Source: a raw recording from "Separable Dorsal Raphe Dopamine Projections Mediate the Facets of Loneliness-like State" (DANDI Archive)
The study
The authors image central amygdala neurons with a head-mounted one-photon miniature microscope through a GRIN lens in freely moving DAT-Cre mice. They ask how dorsal raphe dopamine input and 24 h of social isolation affect the way these neurons represent social and non-social stimuli. Dopamine neurons express red-light-gated ChrimsonR or, as control, tdTomato.

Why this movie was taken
It is one of many sessions comparing group-housed, red-light and isolated conditions; it was not chosen for what it shows and may be uneventful. Male C443 (intermediate rank, tdTomato, no opsin) was group-housed, in a red-light session. Neurons express GCaMP7f, brighter when active. Left: spatially filtered fluorescence. Right: same field, each pixel minus its 25th percentile in this clip. An outer ring is the lens rim, which can flicker with motion; dark halos around active cells come from the filter. The clip covers 59.7 s (200 frames, about 0.3 s apart, 6 raw frames averaged), starting 8.9 min into 16 min, by protocol with a juvenile mouse and an object present. Approach and light-pulse times are not given; no behaviour is shown. The authors had band-pass filtered and motion-corrected it. Scale unknown; the view may be rotated or mirrored.

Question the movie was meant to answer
Does central amygdala activity change during the session, where in the field and when?

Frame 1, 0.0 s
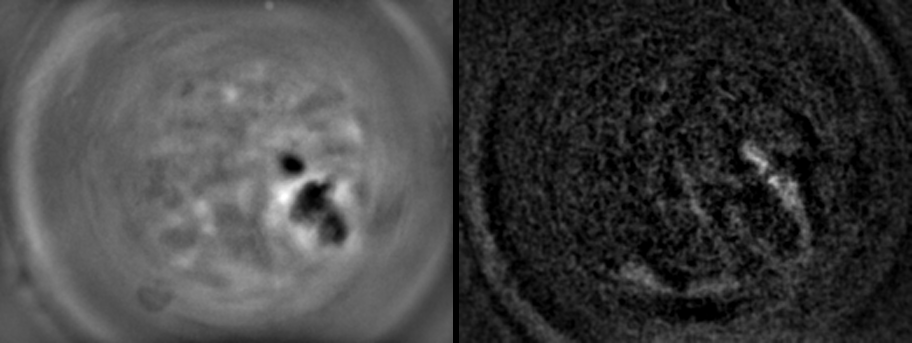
The central amygdala is a mostly GABAergic nucleus whose mixed cell types inhibit one another and send output to brainstem and hypothalamic targets, shaping defensive, appetitive and social responses. Dorsal raphe dopamine neurons project here. Dopamine acting through G-protein-coupled receptors would be expected to adjust excitability rather than trigger spikes directly, but in slices the same axons also release glutamate and evoke fast excitatory currents in most central amygdala cells tested (PMC4752823). When a neuron fires, calcium enters and GCaMP7f brightens within a fraction of a second, then fades more slowly as calcium is cleared. The session asks which cells respond with a juvenile and an object present; because this male's dopamine neurons carry tdTomato without an opsin, red light should drive neither release.

At this moment the population shows no clear firing. The tissue has patchy resting fluorescence with a few small bright spots, perhaps somata, but none stands out as a compact, cell-sized rise in the baseline-subtracted view. What rises instead is a long curved strip along the edge of the dark patches, with fainter arcs elsewhere and at the lens rim. Those patches are probably light-absorbing blood or vessel, or debris, and their bright surround may be partly filtering. Such edge-following signal fits a slight brain shift better than neurons firing together, though active processes or out-of-focus cells there remain possible.

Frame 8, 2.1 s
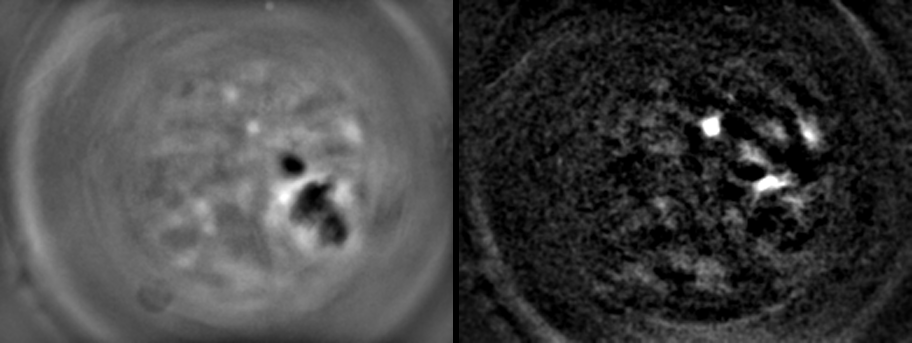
One central amygdala neuron now fires, probably in a short burst that lets calcium in through voltage-gated channels faster than pumps can clear it. Its compact, soma-sized GCaMP7f signal is barely there at 1.2 s, stands out at 1.5 s beside the smaller dark patch, and peaks around 1.8-2.1 s, a rise of little more than half a second. Because it appears in place as a new spot in the filtered view too, tissue shift is a poor explanation.

A second spot, beyond the dark patches near the closest field margin, rises at 1.8 s and is nearly at full strength by 2.1-2.4 s. It is probably another neuron recruited slightly later; it is stretched along the lens edge, as cells near the rim of such a lens can be, though it lies on already bright tissue. The strip along the dark patches has broken up, and one segment between them has intensified. That segment could be an active cell or process, but it lies on a high-contrast edge and the patches are shifting at this moment, so movement is the better explanation. Most of the field stays quiet, so activity is sparse, and its trigger is unknown.

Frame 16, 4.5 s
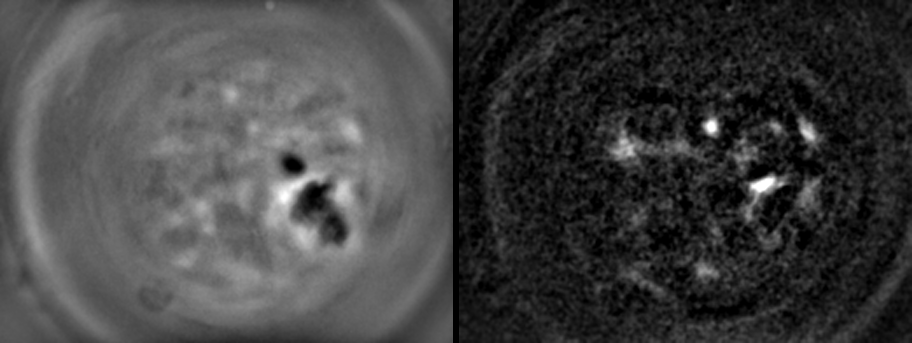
The first neuron is now clearing its calcium. Its GCaMP7f signal stays in place but shrinks and dims steadily from 2.4 s, leaving a small spot at 4.5 s and almost nothing distinct in the filtered view. A rise within about half a second followed by a fall lasting over two seconds is typical of a calcium transient. Isolated spikes usually fade faster with this sensor, so the neuron probably fired a burst, perhaps with a few trailing spikes. The spot near the field margin also weakens after about 3 s, which favours a second, smaller transient.

As these fade, a diffuse patch across the field from the dark patches appears by 3.0 s and strengthens through 4.2 s, with a faint band extending toward the first neuron. It may be out-of-focus neurons or active neuropil; the band does not show a connection. The segment between the dark patches persists, but its changing fringes and tail still suggest movement. Activity is therefore shifting among a few sites, without population-wide recruitment.

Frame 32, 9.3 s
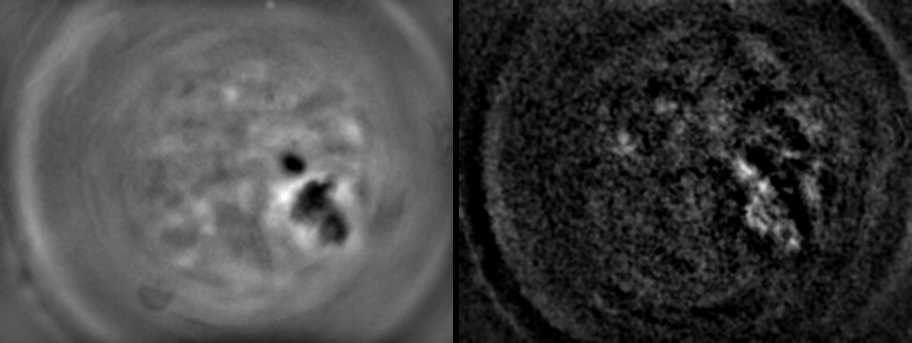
While the first neuron returns toward baseline, another neuron probably fires. A compact GCaMP7f spot just field-centreward of the large dark patch's upper end is hardly visible at 5.1 s, stands out by 5.4-5.7 s, then fades in place over about three seconds. Its fast rise and slow fall match a calcium transient, and its time course does not follow the shifts of the patches.

The first neuron's signal fades in place through 8.4 s and is lost by 9.3 s, about 7 s after its peak; it took about 2 s to halve. In visual cortex this sensor halves in roughly a tenth of a second after a stimulus ends (PMC10060165), so sparse continued spiking or slow calcium clearance probably prolonged the tail. The elongated spot near the margin beyond the patches holds about half its peak until 7.5 s, and the diffuse patch across the field weakens but stays visible, suggesting lingering activity there. A small site deeper in the field starts to brighten after about 7.5 s.

The segment between the dark patches outlasts the fringes around it, but its brightness rises and falls with the position of the patches, so tissue displacement remains the better explanation. At 9.3 s, a textured strip with a dark companion follows the large patch's edge while the lens rim changes too. This points to brain movement, not sudden firing, and could mask weak neuronal signals nearby.

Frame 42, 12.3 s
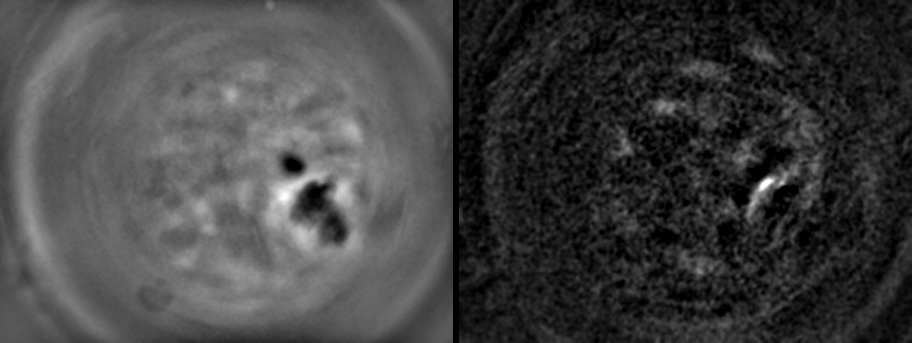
A few neurons or patches of neuropil far from the dark patches probably become weakly active here, while brain movement dominates the strongest signal. By 10.2 s, two diffuse, roughly cell-sized GCaMP7f patches strengthen toward the field margin on the smaller dark patch's side. The outer one peaks around 10.2-10.8 s and then fades, while a compact site deeper in the field stays up. These sites remain detectable at 12.3 s, after the edge pattern has changed, so movement alone explains them poorly. Their low, blurred signals suggest modest firing or out-of-focus sources.

The textured strip holds its shape through 11.7 s, consistent with a sustained displacement. By 12.3 s it collapses as the rim pattern eases, and a dark-flanked arc brightens between the patches. This abrupt swap again fits tissue position rather than a firing cell at that segment. Brightness beside the smaller patch also varies with the strip, so it is not good evidence that the first neuron fired again.

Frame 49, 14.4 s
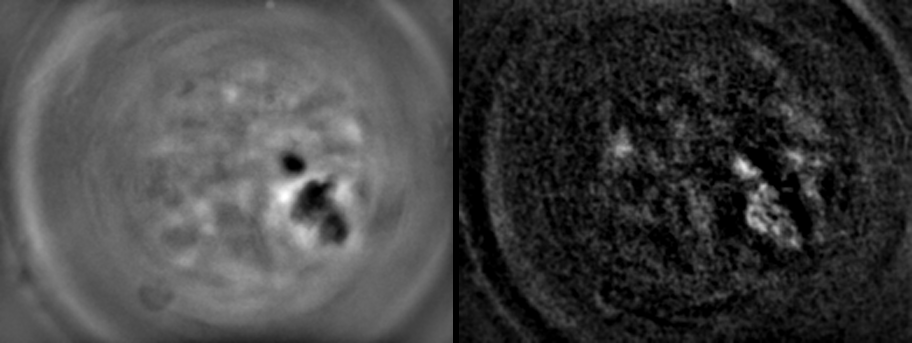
The site across the field from the dark patches, the diffuse patch already active from about 3 s, probably becomes modestly more active before its calcium has cleared. Its GCaMP7f signal has sunk to about a third of its 4.2 s peak, stays low through 13.8 s, and then gains about half again by 14.4-14.7 s, forming a more compact spot in nearly the same place. That small, roughly one-second ramp suggests a few added spikes in the same neuron or tight cluster, or in a close neighbour, rather than one sharp burst. Motion patterns return as it rises, so some of the gain could include displacement. Meanwhile, the compact site deeper in the field fades, consistent with its calcium clearing.

The brain itself appears to move again. The arc between the patches holds through 13.2 s and is gone by 13.8 s; the textured strip then returns along the large patch as the rim shifts. This alternation supports two tissue positions rather than a firing cell at the arc. The spot beside the smaller patch brightens with the strip, so renewed firing by the first neuron remains unproven.

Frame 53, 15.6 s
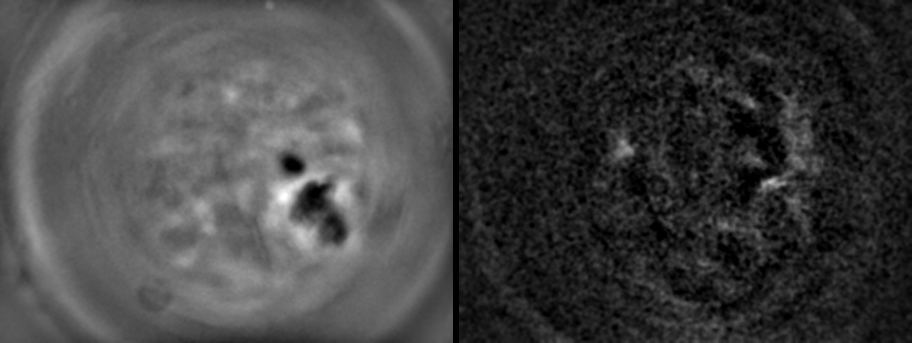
The neuron or tight cluster across the field from the dark patches keeps its calcium raised. Its GCaMP7f spot stays compact and in place from 14.4 to 15.3 s, and is only slightly smaller at 15.6 s. Continued spiking could be balancing calcium removal, although slow indicator decay after a burst would also fit. The spot persists while the edge and rim patterns fade, so displacement explains little of it, and my caution about its last gain at 14.4 s can be relaxed.

The brain meanwhile seems to drift back toward its other position. The textured strip fades over about a second, the rim signal largely disappears by 15.3 s, and the arc between the patches returns at 15.6 s. The spot beside the smaller patch dims along with the strip, which argues further against renewed firing by the first neuron. A diffuse band beyond the patches, toward the near margin, remains and becomes more continuous; weak neuropil activity is possible, but its closeness to the moving edge leaves this unresolved.

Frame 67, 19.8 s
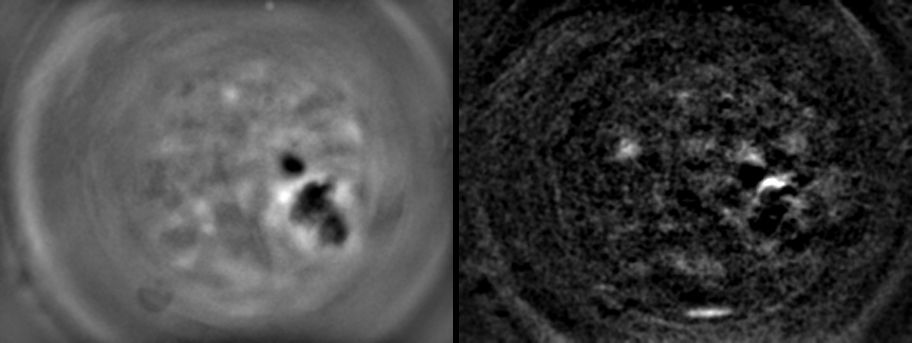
The neuron or tight cluster across the field from the dark patches probably fires again before its calcium has fully cleared. Its GCaMP7f signal holds steady through 16.5 s, then doubles from 17.1 s to a compact peak at about 17.7-18.9 s. The edge and rim patterns are nearly absent then, so this rise is among the better evidence for real activity. The signal declines only slightly by 19.8 s, which favours repeated spiking over slow clearance from a single burst.

A second source joins it. A thin, flat bar at the near margin appears by 17.4 s and grows to 19.8 s, independently of tissue position. The lens blurs and stretches cells near its rim through astigmatism (PMC10838304), and the bar lies along the rim, so it is probably an active peripheral neuron or small group seen through that distortion. Its climb of about two and a half seconds suggests accumulating spikes.

By 19.8 s the brain appears to shift again: the arc between the patches brightens sharply against dark flanks as the rim signal returns. The adjoining spot beside the smaller patch rises too, so it does not establish renewed firing by the first neuron. Because arc and rim now strengthen together, my two-position account was too simple.

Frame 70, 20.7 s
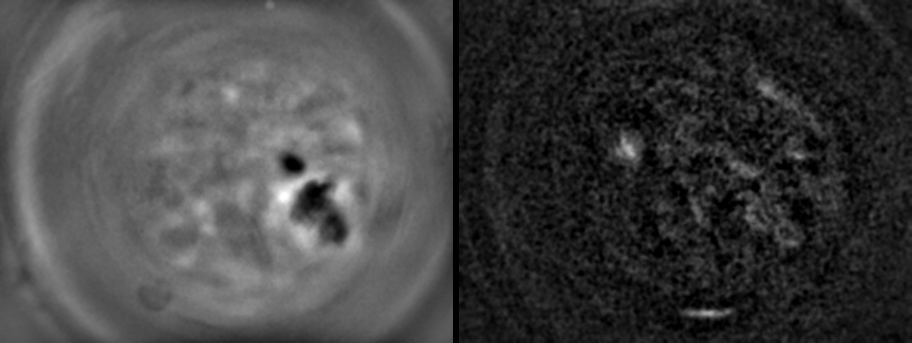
The neuron or tight cluster across the field from the dark patches keeps its calcium raised, about two seconds after the plateau of its latest burst. Its GCaMP7f spot stays in place and holds almost level from 19.2 to 20.4 s, falling only slightly by 20.7 s. Such a slow fall probably reflects continued spiking offsetting calcium removal. The flat, rim-stretched source at the near margin is past its peak and has begun to dim, as expected for a cell clearing calcium.

The brain meanwhile appears to return quickly from its displacement. The arc between the patches, its dark flanks and the rim signal hold through 20.1 s, collapse together by 20.4 s, and the arc is gone by 20.7 s. The spot beside the smaller patch fades with them, again giving no support for renewed firing by the first neuron. The diffuse band toward the near margin also disappears by 20.4 s, so the weak neuropil activity I suggested there now looks less likely.

A faint elongated streak beyond the smaller patch, toward the margin, outlasts the shift. It could be an active process or residual tissue movement.

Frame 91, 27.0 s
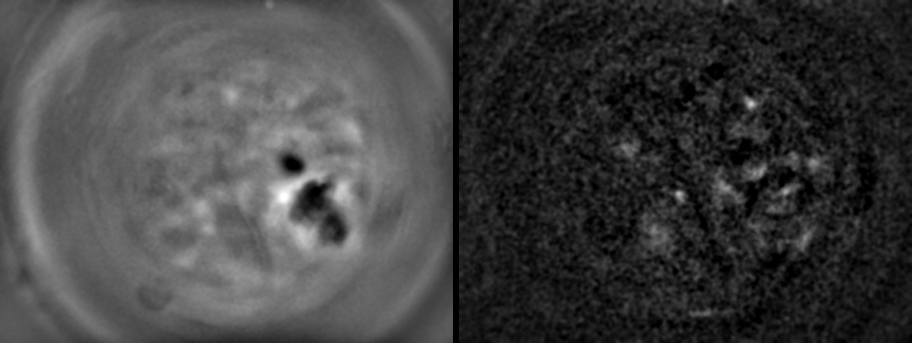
Activity probably passes from one central amygdala site to others, staying sparse. The neuron or tight cluster across the field from the dark patches is finally clearing its calcium: its GCaMP7f spot is strong at 21.6 s, weaker by 22.8 s and faint by 27.0 s, so spiking has probably slowed. The rim-stretched source at the near margin fades over the same seconds.

Meanwhile another neuron probably starts firing beyond the smaller patch. Its signal is barely visible at 22.8 s, compact by 24.0 s while the rim is quiet, and still in place at 27.0 s after dipping, which suggests repeated spiking. A second small spot, toward the field centre, appears at 24.0 s and is strong by 24.6-24.9 s. Most of that rise comes while the tissue is near its resting position, and the spot persists as movement comes and goes, so it is probably a neuron. The diffuse patch near it lights up within the same second, which suggests out-of-focus cells or neuropil recruited with it.

The earlier streak is gone by 21.6 s. It rose and fell over about two seconds and briefly outlasted the shift, so residual movement or a weak transient in a cell there both remain possible. Fringes around the dark patches keep changing form and at 27.0 s still suggest displacement. The overlap does not show that these neurons inhibit one another.

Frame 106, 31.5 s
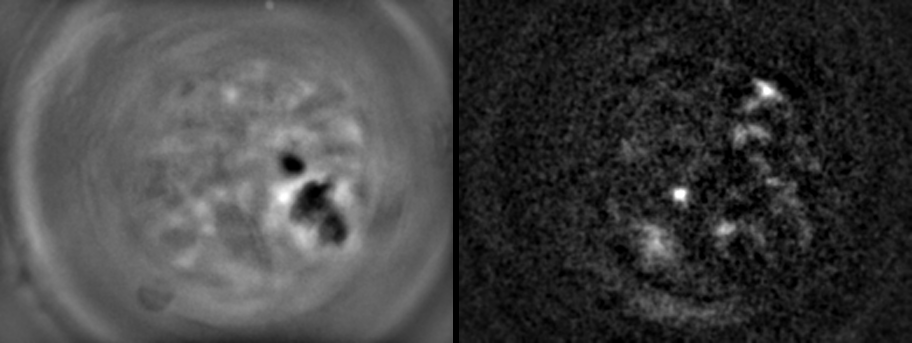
Several central amygdala sites now become active within about two seconds, the broadest recruitment so far, though most of the field stays quiet. The small spot toward the field centre is now convincingly a neuron: its GCaMP7f signal, renewed at 27.3 s, dips by 28.2 s, jumps at 28.8 s and climbs again to a peak near 30.6 s, staying strong and in place at 31.5 s as the fringes around the dark patches fade. This stepped climb suggests repeated bursts loading calcium faster than the cell clears it.

Beyond the smaller patch, a second source just marginward of the earlier neuron appears by 28.8 s and soon outshines it. It is probably a neighbouring cell, although its irregular shape could include a process or some displacement. A weaker spot beside the large patch emerges at 30.0 s, and the diffuse patch near the central neuron strengthens together with it by 30.6-30.9 s, suggesting out-of-focus cells or neuropil. Shared input could explain the overlap, but its trigger is unknown. The broad, faint arc at the near margin could be out-of-focus activity smeared along the lens edge, or movement.

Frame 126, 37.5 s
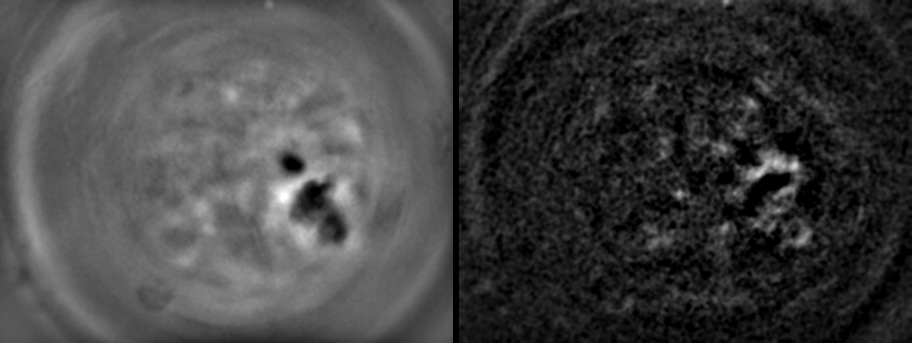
The neurons recruited together are now mostly clearing their calcium, so the broader episode ends without a new wave. The central neuron's GCaMP7f signal falls steadily in place from 31.5 s, is small by 35.4 s and leaves only a faint spot at 37.5 s. A fall this slow suggests that its firing tapered off rather than stopped at once, though slow calcium clearance could contribute. The diffuse patch near it declines over a similar period, as expected if out-of-focus cells or neuropil were active with it.

Beyond the smaller patch, the outer source dims by 33.6 s, splits into two small spots at 34.5 s, brightens again at 35.4 s and is largely lost by 37.5 s. The two spots support neighbouring cells, and the rebound may be a second burst, but tissue shift could also reshape them.

A strip and dark groove along the large patch develop from 32.4-33.6 s, weaken at 36.6 s, then sharpen with the rim at 37.5 s. This fits renewed brain displacement, which may hide weak activity there.

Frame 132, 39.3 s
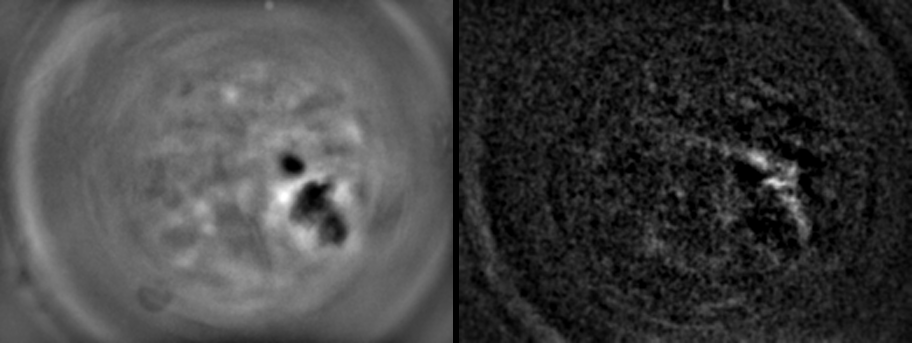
The recruited cells finish clearing calcium, and no new neuron convincingly fires. The central neuron's GCaMP7f spot stays in place but shrinks, still detectable at 38.7 s and barely above background by 39.3 s. The diffuse patch near it also thins, and the remaining spot beyond the smaller patch is largely lost by 38.4 s. This continued slow decline fits fading activity and calcium clearance.

The brain probably shifts partway back, then moves again. The strip and groove at the large patch reorganise by 37.8 s into a band along its outer edge. That band softens as the rim quiets around 38.4-38.7 s, then sharpens with dark flanks by 39.3 s as the rim signal returns. Brightness at and between the patches is therefore poor evidence of spiking.

A faint straight band runs from the smaller patch into the field from 38.4 s, even while the rim is quiet. It could be neuropil or a vessel edge, but its continuity with the moving edge makes displacement at least as likely.

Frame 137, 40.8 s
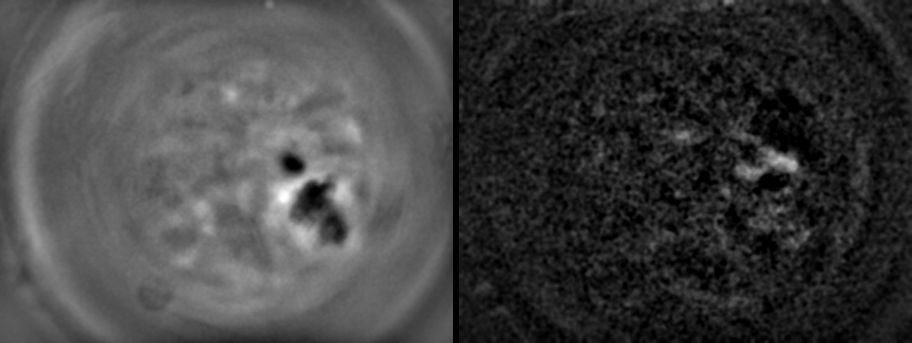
Most central amygdala neurons stay quiet, and the broader recruitment has not restarted. The central neuron's GCaMP7f signal remains close to background, consistent with calcium near its resting level.

The brain probably settles briefly, then shifts again. The band along the large patch fades by 39.9 s as the rim quiets, and the straight band running into the field goes with it, which favours displacement over neuropil or a vessel edge. By 40.2 s the large patch's edge and the rim partly return; by 40.8 s the edge has broken into separate fragments.

One compact spot between the patches, at their outer side, is clearest at 39.9-40.5 s and stays in place, even in the quietest frame. It could be a neuron holding its calcium raised, but its contrast edge and lopsided dark flank make sustained displacement equally plausible. A small elongated signal farther into the field stands out only at 40.8 s, too briefly to call firing.

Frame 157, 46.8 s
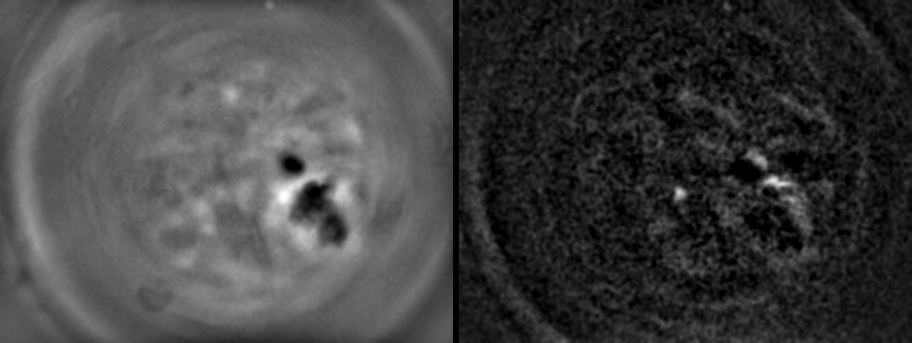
The central neuron that took part in the earlier broad recruitment probably starts firing again at the end of this interval. Its compact GCaMP7f spot reappears in the same place, not distinct at 45.9 s, rising at 46.2-46.5 s and clear at 46.8 s, so calcium rose within about a second. The spot lacks the dark flank seen at moving edges, but the rim and patch edges shift in the same frame, so its persistence will be the test. Before this, most of the population stays quiet, and the elongated signal seen at 40.8 s is gone by 41.7 s.

The brain keeps moving around the dark patches. The site between them separates into a spot and a band at 41.7 s, becomes an arch, then only a straight streak by 44.7 s, and a new bar with dark flanks at 46.8 s. A fixed soma should not keep changing shape like this, so a neuron holding its calcium raised there now looks less likely than displacement.

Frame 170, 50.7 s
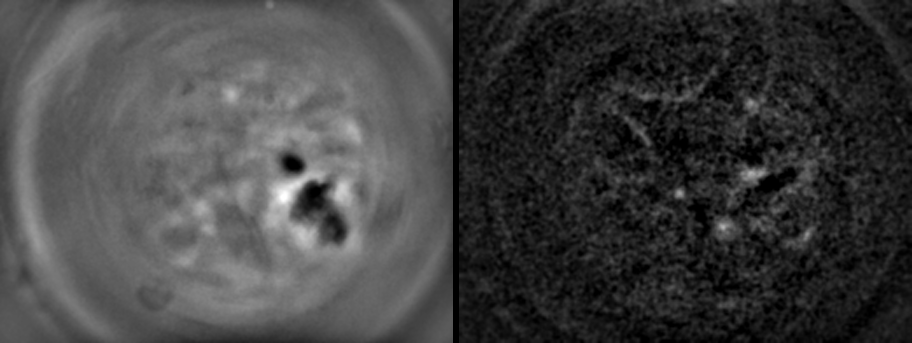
The central neuron passes the persistence test: its GCaMP7f spot stays in place as the edge and rim signals collapse between 47.4 and 49.5 s, so it probably did fire. The spot fades through this period, consistent with calcium clearance after a short burst.

A second neuron or tight cluster becomes active between that cell and the large dark patch, where the weaker spot of the 30 s recruitment lay, so it is probably the same source firing again. Its signal is diffuse at 47.4-48.0 s and gathers into a rounded spot by 49.5 s, strengthening while the movement signal falls, which favours real activity. The gradual rise and soft halo suggest accumulating spikes in a slightly out-of-focus source. Both sites dim at 50.1 s and recover at 50.7 s; a shared dip this brief could reflect a small focus shift rather than coordinated firing.

Beyond the smaller patch, the inner of the two neighbouring sites from that recruitment also returns: it rises by 47.7 s and reaches about two-thirds of its earlier peak near 50.4 s, probably modest firing by the same cell. By 50.7 s the brain appears to move again: a new dark-flanked bar forms near the patches, and thin curved lines, perhaps vessel edges, appear far from them.

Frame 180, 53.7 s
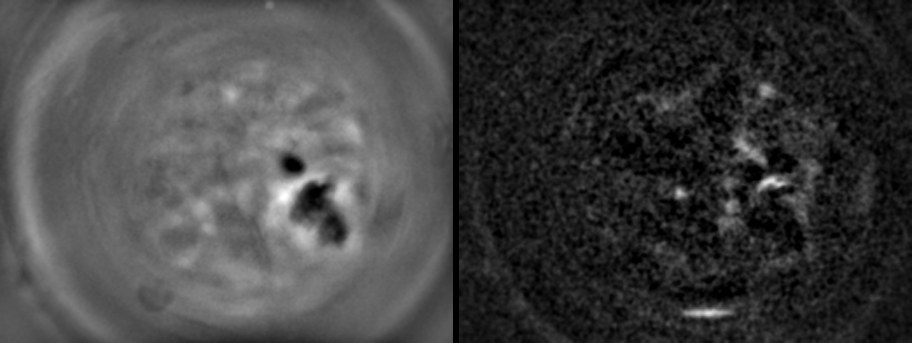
Two central amygdala neurons probably fire almost together, leading a second small recruitment. The neuron near the field centre, still dim at 50.7 s, brightens by 51.3 s and peaks at 51.6 s, so a new burst adds calcium before the last has cleared. A compact GCaMP7f spot between it and the large patch appears over the same frames. It sits just beside the soft, rounded source, which fades, so this is a separate cell, in the place where a neuron fired alone at about 5.5 s. Each of the two has therefore also been active without the other, so they are not a fixed pair. Both spots hold their places as movement patterns change and decline by 53.7 s, the second one faster, which suggests calcium clearance. Shared input could explain the matched onset, though brain position also changed then and may exaggerate it.

Other cells join. The flat, rim-stretched source at the near margin, probably a peripheral neuron or small group, climbs again from about 51.3 s to 53.4-54.0 s, and beyond the smaller patch the outer of the two neighbouring sites rises from 52.5 s to 53.4 s, probably a cell firing again. The arc between the patches at 53.7 s fits renewed displacement.

